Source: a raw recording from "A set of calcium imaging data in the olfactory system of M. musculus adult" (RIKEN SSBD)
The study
Two-photon GCaMP imaging in living adult mice of sensory neurons, their axon terminals in olfactory bulb glomeruli, and mitral/tufted cells, comparing activity during nasal airflow (natural breathing, artificial sniffing or continuous flow) and during odors at several dilutions.

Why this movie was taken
It is one trial of a series pairing guaiacol or acetophenone with periodic or continuous airflow. This one is labelled guaiacol 1:1000 with periodic airflow, one artificial sniff per 0.6 s (both inferred from labels). The cells are mitral/tufted, probably dendrites in glomeruli (inferred); the GCaMP variant is not recorded. Both panels show the same 509 x 24 µm strip. Top, gray: fluorescence, fixed contrast. Bottom: dF/F against the mean of 47-52 s; black no change, red +30%, yellow +80%, white +150% or more, blue -25%, cyan -50%. 207 frames, 0.106 s apart, each the mean of 3 scans, cover 47.0 to 68.8 s of a 76 s recording. Odor onset, about 54 s, is inferred; offset is unknown. Averaging and the 4 µm blur limit fine detail; motion and bleaching are uncorrected.

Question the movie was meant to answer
Does fluorescence in this strip change around the odor period or with the sniff cycle, and if so where, when and in which direction?

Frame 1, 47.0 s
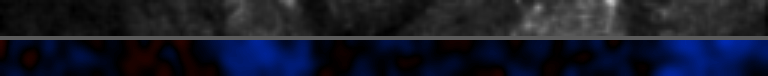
These are mitral and tufted cells, the olfactory bulb's output neurons, probably seen through their dendritic tufts in several neighbouring glomeruli. Each glomerulus gathers axons from sensory neurons expressing one receptor type. Those axons release glutamate onto the tufts, and calcium entering through glutamate receptors and voltage-gated channels brightens GCaMP. Periglomerular and granule cells inhibit the same output cells, so an odor can raise or lower their calcium. Airflow matters in itself: each sniff delivers odor in a pulse, and in other work moving air alone is thought to drive sensory neurons, partly by mechanosensation [PMC7378796]. The trial asks how guaiacol acts on cells already receiving a sniff every 0.6 s.

No odor should be present yet. Patches of brighter neuropil, the brightest with a granular texture, are separated by dimmer tissue and probably correspond to separate glomeruli. Two patches, a moderately bright one and one at the far end beyond the brightest, sit roughly 10-15% below their own 47-52 s means, while the brightest stays near its mean. Calcium in those two therefore varies before odor, perhaps because this frame falls between sniff-driven peaks. Slow spontaneous activity or tissue motion could also explain it; a dip returning every 0.6 s would favour the sniff.

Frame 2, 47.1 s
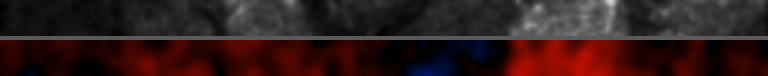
Mitral and tufted tufts in several glomeruli gain calcium together within about 0.1 s, before any odor should have arrived. The brightest glomerulus climbs from near its baseline mean to nearly 20% above it. The two patches that had been low recover to slightly above their means, so their rise is almost as large. A rise this fast fits a volley of glutamate from sensory axons that depolarizes the tufts and opens calcium channels, probably set off by an airflow pulse.

The dim tissue just before the brightest glomerulus stays slightly below its mean, so the gain is not uniform. That region may get little airflow-driven input or be held down by local inhibition, but the signal there is weak. The granular texture of the brightest patch brightens without gaining relative contrast, so there is no clear sign that it simply came into sharper focus. One rise cannot establish a sniff rhythm; a matching rise about 0.6 s later would support it.

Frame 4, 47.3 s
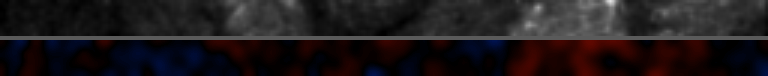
The tufts pass through a brief peak in calcium and are falling again, still before odor should arrive. The brightest glomerulus reaches about 25% above its mean at 47.2 s, then drops to roughly 5% above by 47.3 s. The moderately bright glomerulus peaks with it, near 15%, and returns almost to its mean; dimmer neuropil at that end slips slightly below.

The shared peak suggests a common drive such as an airflow pulse, and the rise and fall so far fit within one 0.6 s sniff cycle. Once glutamate release stops, pumps and exchangers clear dendritic calcium, and local inhibition probably shortens the depolarization. However, losing most of the signal in about 0.1 s is fast for many GCaMPs, so tissue moving slightly in depth may contribute. The dim tissue just before the brightest glomerulus never brightens, which argues against a purely uniform brightness artifact.

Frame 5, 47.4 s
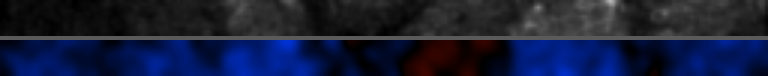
Calcium in the tufts of most glomeruli keeps falling and now passes below the mean. The brightest glomerulus drops from about 5% above its mean to roughly 12% below it, and the moderately bright one falls to about 14% below. Between sniffs, calcium clearance and inhibition from periglomerular and granule cells could produce such a trough.

The tissue just before the brightest glomerulus does the opposite, rising slightly, to only about 3-5% above its mean. Its cells may be driven later in the sniff cycle or released from inhibition; in other work, mitral and tufted cells lock to different sniff phases even without odor [PMC7378796]. But a quick loss with an opposite gain next door, and a slightly altered fine texture in the brightest patch, also fits tissue moving through the focal plane, perhaps with breathing. Repetition every 0.6 s alone would not separate these, since airflow could drive both.

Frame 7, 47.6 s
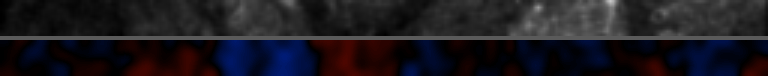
Tufts in the brightest glomerulus pass through a calcium trough and refill first, still before odor should arrive. At 47.5 s they reach about 20% below their mean, then return almost to the mean within one frame. The moderately bright glomerulus also bottoms out at 47.5 s, near 20% below, but is still about 7% down at 47.6 s. The dim tissue on either side of it rises to about 5% above its mean, while the slight gain beside the brightest glomerulus fades.

Much of this arrangement, with the brightest glomerulus near its mean and the moderately bright one low, resembles the state at 47.0 s, about one sniff earlier. That is the first hint of a 0.6 s rhythm. A new airflow-driven glutamate volley is probably beginning, and glomeruli may refill at different delays because their sensory inputs or local inhibition differ. Airflow-locked tissue motion could repeat the same way, so the cause remains open.

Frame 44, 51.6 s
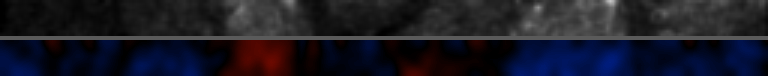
Mitral and tufted tufts still show no lasting shift before odor; their signal keeps cycling with a period of 0.6 s. In the latest cycle, the brightest glomerulus falls to about 20% below its mean at 51.0 s, rises to nearly 20% above at 51.3 s, then drops again by 51.6 s. The rhythm follows the air pulses: in companion trials with continuous airflow it is almost absent before odor.

The glomeruli reach their troughs nearly together but do not fall together. The moderately bright one peaks at 51.4-51.5 s, near 25%, and is still slightly raised when the brightest is about 8% below its mean; on average it runs some 30 ms later. Longer sensory input or weaker local inhibition could prolong its calcium. The dim tissue before the brightest glomerulus again runs opposite, though by only about 3%, consistent with another sniff phase or with inhibition.

The tissue stays within a fraction of a micrometre sideways over these cycles, so lateral movement cannot explain the swings. Airflow-locked movement in depth could still add to them, since the brightest glomerulus's fine texture differs slightly between peaks and troughs.

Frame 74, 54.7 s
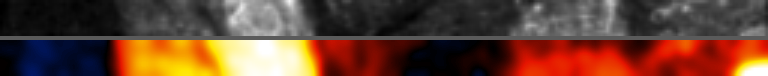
Guaiacol has probably reached the epithelium, and a subset of glomeruli now responds well beyond the airflow rhythm. After an ordinary trough at 54.1 s, tufts in the moderately bright glomerulus rise to about 30% above their mean by 54.4 s, barely beyond earlier peaks. They dip only partly, then jump within one frame to about 140% at 54.7 s, close to the top of the display's range. Dim tissue beyond it, which had only cycled by about 10%, reaches about 60-75%, probably a second responsive glomerulus. A small spot at the far end passes 140% one frame earlier, perhaps a cell body or dendrite with earlier input.

The brightest glomerulus dips about 16% below its mean at 54.6 s before reaching about 30% above, so its response is weaker so far. Tissue just before it and at the opposite end hardly changes. Receptor-specific input, with sensory axons releasing more glutamate onto some tufts, would explain this selectivity. The responding glomerulus keeps its ring-like texture as it brightens, so movement is unlikely to explain most of the gain.

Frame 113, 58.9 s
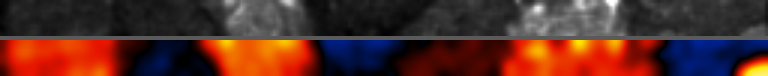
The guaiacol response recruits nearly the whole strip within half a second, then sorts into sustained and adapting glomeruli. The brightest glomerulus jumps to about 140% above its mean by 55.0 s, only 0.1-0.2 s behind the moderately bright one, so its weak start was a short delay; its sniff peaks then settle near 126%. The moderately bright glomerulus reaches or exceeds the display's 150% limit until about 57 s and still nears it. Both hold floors roughly 35-60% above their means in later troughs, which before odor fell below the mean. Glutamate input renewed each sniff, before calcium fully clears, could sustain this floor.

Other tissue adapts fast. The dim tissue beyond the moderately bright glomerulus peaks near 100% at 55.0 s and drops to sniff peaks of 25-35%. The tissue on its other side flashes to about 50% and is back near its mean by 55.7 s, and the far end declines from about 75% to peaks near 25%. Falling sensory glutamate release or local inhibition could do this; in other work, glutamate input to these tufts itself often adapts over successive sniffs [PMC8059884].

The opposite end starts last, near 55.0 s, and climbs to 20-50%. It had cycled in step with the bright glomeruli, but now peaks about 0.24 s after them, while they are low, fitting slow sensory recruitment with a later sniff phase. Only the tissue just before the brightest glomerulus hardly rises.

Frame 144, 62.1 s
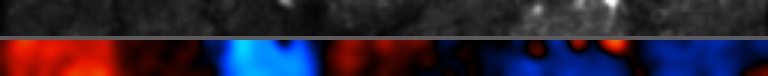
Guaiacol-driven excitation ends and gives way to suppression in the strong responders. The last full peaks, about 125-140%, come at 60.2-60.4 s; calcium then falls without another peak and crosses the mean near 60.9 s, so the odor probably stopped around then. Tufts in the moderately bright glomerulus keep sinking and sit about 40% below their pre-odor mean by 62 s, with almost none of their earlier rhythm. Neuropil in the brightest glomerulus cycles shallowly between about 30% and 10-15% down, while a few small spots there, perhaps cell bodies or thick dendrites, remain at or above their means. The far end beyond it is also lowered, by 10-20%.

Simple washout should restore the airflow rhythm. Periglomerular and granule cell inhibition could outlast excitation, or sensory axons may release less glutamate. In other work, suppressed calcium in these tufts was nearly always matched by suppressed glutamate input [PMC8059884], and habituation after 30 s of odor arose in the sensory neurons [PMC4585128], which leans toward the sensory side. Odor and mechanical responses are reported to share the cAMP pathway, so adaptation could blunt both.

The opposite end stays about 25-35% above its mean through the last cycle and declines only slowly, a sustained response that outlives the others. Its gain argues against bleaching alone, and the spots' stable positions against a large shift, though slow focal drift could contribute.

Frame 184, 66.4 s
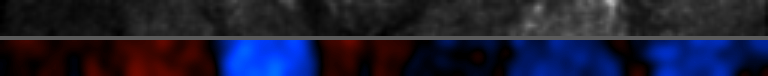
The system is settling after guaiacol: late excitation fades, the airflow rhythm partly returns, and suppression persists. Tissue at the opposite end, 25-35% above its mean at 62.1 s, has declined steadily and now cycles between near its mean and about 15% above. The small spots in the brightest glomerulus lose their raised signal, so their calcium has probably been cleared as well.

All strong responders remain low. The moderately bright glomerulus stays flat near 40% below its mean until about 64 s, then regains a small rhythm and cycles about 27-40% below. The brightest swings from about 30% below to between 10% below and just under its mean. Its troughs are somewhat deeper than the 20-25% before odor, and its sniff-evoked peaks, then 15-20% above the mean, no longer clear it, so its whole cycle has shifted down. The far end, which had also responded, cycles 12-21% below. Weaker sensory glutamate release would lower both floor and peak; lingering inhibition could do the same. Tissue just before the brightest glomerulus still rises while the bright glomeruli are low.

Partial recovery disfavours bleaching alone, but slow focal drift could still hold the signal down, and airflow-locked movement may contribute to the rhythm.

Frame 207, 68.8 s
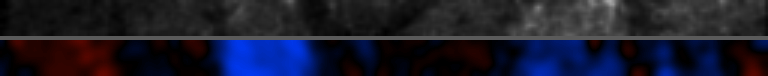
Tissue that responded only briefly or late is back near its pre-odor state, but the strong responders still carry an after-effect of guaiacol. The brightest glomerulus swings from about 30% below its mean at 68.5 s to about 7% below at 68.7 s, much as it has for several seconds, so its sniff-evoked peak shows no clear further recovery. The moderately bright one, now cycling from about 38% to 20-24% below, is recovering slowly. The far end beyond the brightest glomerulus is still 11-22% down until the last two frames, when it comes within about 5%.

Late excitation at the opposite end has ended. That tissue swings only about 5% either side of its mean, nearly in step with the bright glomeruli rather than opposite them as at 58.9 s. The tissue before the brightest glomerulus keeps its opposite rhythm, peaking at 68.3-68.4 s.

With airflow continuing, weaker sensory glutamate release or lingering periglomerular inhibition probably holds the responders down. The deficit stops sharply at the moderately bright glomerulus's edges while its immediate neighbours sit near baseline, which favours local suppression over uniform bleaching; focal drift remains possible, as does movement contributing to the rhythm.

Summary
Mitral/tufted tufts, probably in several glomeruli, receive glutamate from receptor-specific sensory axons, while local interneurons restrain them. From 47.0 to 54 s, before odor, their calcium cycles every 0.6 s by about 20% either side of the mean in the two bright glomeruli, while the dim tissue before the brightest runs weakly opposite. At 54.6-54.8 s guaiacol drives selected glomeruli: the moderately bright one reaches the display's 150% limit, and the brightest follows 0.1-0.2 s later, reaching about 140% by 55.0 s and holding sniff peaks near 126%. Sniff-paced peaks ride on a raised floor, probably because each sniff renews glutamate release before calcium clears. Dimmer tissue on both sides of the moderately bright glomerulus bursts to about 100% and 50%, then adapts within a second; the far end adapts over several. The opposite end starts last, climbs to 20-50%, and peaks half a cycle late. Excitation collapses after 60.2-60.4 s and crosses the mean near 60.9 s, which suggests odor ended near then. The strong responders then sink below baseline, the moderately bright one by about 40%, while the opposite end fades only by about 66-67 s. By 68.8 s the moderately bright glomerulus remains clearly low. Weaker sensory release or lingering inhibition probably holds it down.

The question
Yes, on both counts. Fluorescence rises in the odor period, from 54.6-54.8 s to about 60.9 s, strongly in the two bright glomeruli and a far-end spot, transiently in dim tissue on both sides of the moderately bright one, and slowly at the opposite end; only the tissue just before the brightest hardly responds. It then falls below baseline in the strong responders and the far end. A companion trial with the same label repeats all of this. It also changes with the sniff cycle: the 0.6 s rhythm is present before odor, grows during it, and returns weakly afterward. In continuous-airflow trials it is nearly absent before odor, so pulsed air drives it. Lateral motion is too small to produce it; movement in depth could add to it. Odor timing remains inferred, and no odor-free trial was compared.

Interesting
1. Suppression outlasts excitation by about 8 s, to the end of the movie, and is deepest in a strong responder. It seems to follow a glomerulus's own excitation: in a companion acetophenone trial the brightest glomerulus is not excited and afterwards keeps its full airflow rhythm, which argues against bleaching or general focal drift. It could reflect interneuron inhibition or adapted sensory axons; other work found that tuft suppression nearly always came with suppressed glutamate input [PMC8059884]. I am confident of the drop, unsure of its cause. Imaging axon terminals and tufts together would separate these; blocking GABA receptors locally would test inhibition.

2. Glomeruli differ in time course. The two bright ones reach near-full strength within one sniff and sustain it, the brightest's far edge declines slightly after 55.5 s, neighbouring tissue adapts quickly, and the opposite end is excited late and outlasts the odor by several seconds. This could reflect receptor affinity, adaptation or release from inhibition. I am fairly sure of the pattern because the companion trial repeats it; trials across dilutions with sensory-axon imaging would test the cause.

3. Phase differs between tissues and can change. The opposite end cycles in step with the bright glomeruli before odor but about 0.24 s later during it, and does the same during odor under continuous airflow, which argues against airflow-locked movement there. Tissue before the brightest glomerulus cycles opposite by only a few percent before, during and after odor. It may contain cells tuned to another sniff phase, as mitral and tufted cells can be [PMC7378796], but movement in depth could mimic so small a signal. Tracking depth with a second, calcium-insensitive channel would test it.

